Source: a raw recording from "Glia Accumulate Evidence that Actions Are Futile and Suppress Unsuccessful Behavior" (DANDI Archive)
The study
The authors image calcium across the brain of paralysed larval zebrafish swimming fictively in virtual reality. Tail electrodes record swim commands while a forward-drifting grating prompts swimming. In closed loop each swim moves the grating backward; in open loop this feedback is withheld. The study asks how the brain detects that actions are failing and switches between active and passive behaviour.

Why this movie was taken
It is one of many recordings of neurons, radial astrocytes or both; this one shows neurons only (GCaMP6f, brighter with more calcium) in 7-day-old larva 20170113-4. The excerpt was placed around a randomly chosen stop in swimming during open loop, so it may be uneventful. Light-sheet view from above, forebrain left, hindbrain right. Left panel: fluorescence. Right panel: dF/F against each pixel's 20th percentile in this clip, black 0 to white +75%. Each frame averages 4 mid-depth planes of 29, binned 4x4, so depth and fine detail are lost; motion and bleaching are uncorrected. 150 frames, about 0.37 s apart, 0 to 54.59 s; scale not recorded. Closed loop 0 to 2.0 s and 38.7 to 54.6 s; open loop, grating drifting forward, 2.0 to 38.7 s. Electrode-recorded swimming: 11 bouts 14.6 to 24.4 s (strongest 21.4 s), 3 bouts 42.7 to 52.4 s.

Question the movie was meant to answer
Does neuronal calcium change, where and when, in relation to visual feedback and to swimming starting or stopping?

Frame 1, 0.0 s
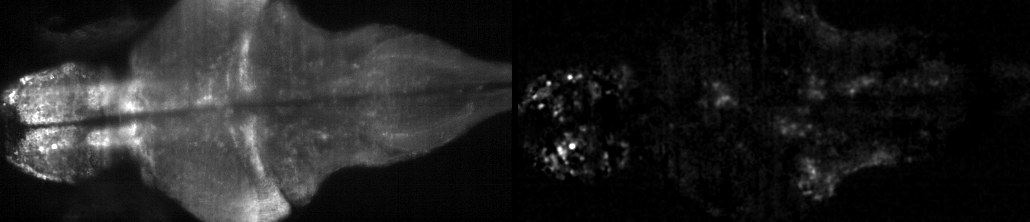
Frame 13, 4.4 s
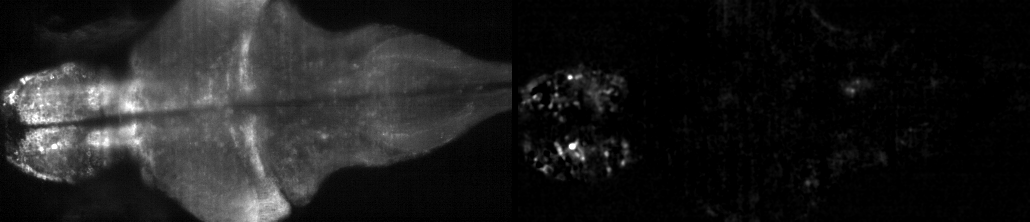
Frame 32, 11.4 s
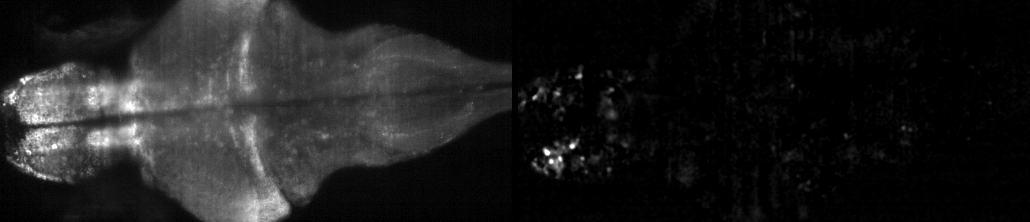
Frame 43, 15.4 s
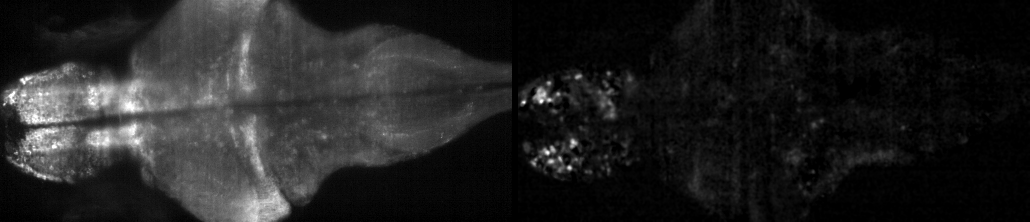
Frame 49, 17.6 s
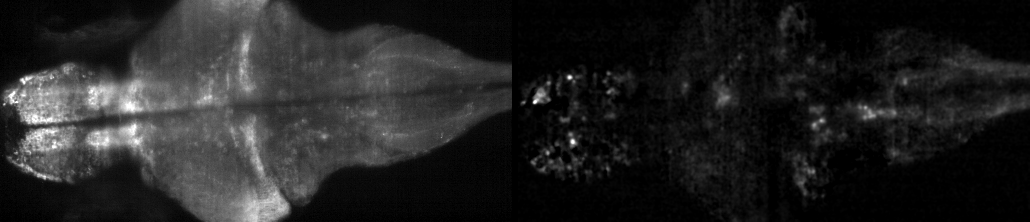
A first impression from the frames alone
Paramedian hindbrain activity may change sides every several seconds, during and between swims. Seen: a side A group is active at 0 to 6 s. A side B column dominates at 16.9 to 19.1 s, then loses signal from 20.5 s as side A cells brighten. A compact side A group stays active at about 31 to 37 s, dims by 38.8 s as a weak side B band appears, and is visible again at 43.6 to 48 s. Known: larval zebrafish have a paired anterior hindbrain oscillator whose sides alternate over roughly 10 to 20 s and bias turns. Inference: the mid-series side change, read in the notes as recruitment, may be such a slow switch during swimming. Against a clean switch, both sides are strong at 23 to 25 s and the groups may not be exact mirror partners.

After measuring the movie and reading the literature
Hindbrain activity swaps sides during and between swims
In one paralysed zebrafish larva, nerve-cell groups beside the hindbrain midline changed which side was more active four times in 55 seconds, twice with no swimming recorded, resembling an already known left-right steering and gaze circuit that could not be identified here for certain.

Larval zebrafish carry a paired hindbrain circuit whose two sides take turns, biasing swims and gaze for seconds at a time. The first reader suspected it behind a change of side beside the midline. The change of side is real; the identification stays a likely resemblance.

The decisive tests, left and right electrode amplitudes, eye position and an atlas, cannot be run here. The substitutes are mixed. Spinal-neuropil asymmetry matched the dominant side in 11 of 15 bout-like rises in the main swim series but in 0 of 8 outside it, including 0 of 3 at the later bouts. The two sides are not antiphasic overall: r is +0.35 across the clip and -0.02 after 28 s, clearly negative only when the window starts at 31 s.

What is seen is a repeated change of dominance. With drift at most 0.05 px, the mid pair reversed four times under a fixed rule and an anterior pair five times, against none to two in eight control pairs. During the swim series B fell from 32 to about 18% while the spinal signal doubled, so recruitment alone does not explain it. Between swims, B jumped in one frame at 37.74 s and A at 41.77 s, each about a second from, and before, the loop change or next bout. These were the largest such steps on their sides outside the main swim period, in only 2 and 1 of 36 patches. The two levels agree in 98 of 104 frames over the clip, but not above chance after 28 s.

In five other fish, dominance goes and returns in two, changes once and weakly in two, and never in one. No-swim correlation between sides is positive in all five. In one fish, side A leads after both later grating onsets, so visual locking may contribute there.

Wolf et al. is the nearest paper opened: the oscillator keeps alternating near 20 s with eyes fixed, paces saccades, and a few cells in rhombomeres 4-7 join in. Dunn et al. tie it to fictive turns. This predicts side changes without swims and makes the oscillator and its gaze partners the best explanation (about 60%). Saccade/eye-position cells, or asymmetric recruitment of unlike premotor groups, remain open. Four-plane averaging could pair different cells across the midline, and a 55 s excerpt cannot give a period.

The source paper could not be opened; its abstract does not mention alternation. What is left as new is only the setting, futile swimming and the quiet after it, in few events.

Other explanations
1. Mid pair is mainly saccade/eye-position circuitry, not ARTR proper: about 35%, overlapping with the favoured view because the oscillator paces saccades. For: one-frame steps and caudal spread. Against: shared swim-period lateralisation with the anterior pair. Untestable without eye position.
2. Different, incompletely mirrored premotor groups recruited asymmetrically by swims of differing strength or form: about 30%. For: positive raw correlations, posterior A group (x 380-435) rises only with strong swims after 20 s, 5 of 5 other movies positive. Against: B falls as drive rises (1 event); 2 handovers in the main movie occur with no swims.
3. Visually locked lateral response: about 8%. For: in rec_15986381 A leads after 2 of 2 later grating onsets. Against: in the main movie the 37.7 s step precedes the 38.7 s loop change and no grating change is recorded at either step.
4. Motion, focus, projection or display artefact: about 3%. Drift <=0.05 px; steps confined to 2 and 1 of 36 patches; present in linearised raw fluorescence. Averaging 4 planes and 4x4 binning cannot create one-sided timing, but can merge different cells at different depths into a false 'mirror pair', and a tilted fish would show different depths on the two sides. A 55 s excerpt placed at a swim stop, with the baseline taken within it, cannot give a period and can shift which side appears active when signals are near zero (for example 38.5-41.5 s).

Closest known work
Nearest, opened: PMC5608914, Wolf et al. 2017. Same: paired rostral hindbrain population alternates in antiphase (period 19.9 +/- 4.8 s) with eyes fixed, paces saccades, with a small number of cells in rh 4-7 joining. Differs: whole populations over long recordings with clear antiphase; no futility paradigm.
PMC4841782 (opened), Dunn et al. 2016. Same: paralysed fictive preparation and light-sheet; antiphasic clusters in rh 2-3 tied to ipsilateral fictive turns, tuned cells also further caudal, recruited by whole-field motion. Differs: turn direction was measured with electrodes; spontaneous swimming.
PMC10171858 (opened): left-right flipping and persistence of the ARTR with temperature.
Abstract only: PMC12803470, PMC3674334, PMC6936144 and PMC8209155 (eye-position and saccade neurons).
Left as new: only the setting, side changes during futile swimming and the following quiet period.

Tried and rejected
- My first version said spinal increments favoured B in 'all five' at 15.8-18.3 s; it is 4 of 4, with 14.7, 19.1 and 20.2 s mismatching. Corrected to 11 of 15 in the swim series and 0 of 8 outside.
- My first version used r = -0.62 (31-49 s) as main evidence; it depends on the window and is demoted.
- After-28 s agreement of two levels (r 0.42): not above chance, withdrawn.
- Counting rec_15986381 by window means suggested more reversals than the fixed rule gives (2).
- Spinal-regressed spinal A versus B gives r = -1 by construction; ignored.
- Posterior strips (x 380-435): r 0.96, no alternation.
- Bright slow arc at x 440-475 from 32 s is separate and contaminates the x 450-505 ROI, so x 480-508 was used.
- First midlines of two movies were wrong and redone.
- rec_15986374 moved 2.6-5.2 px before registration; its small late values are weaker.

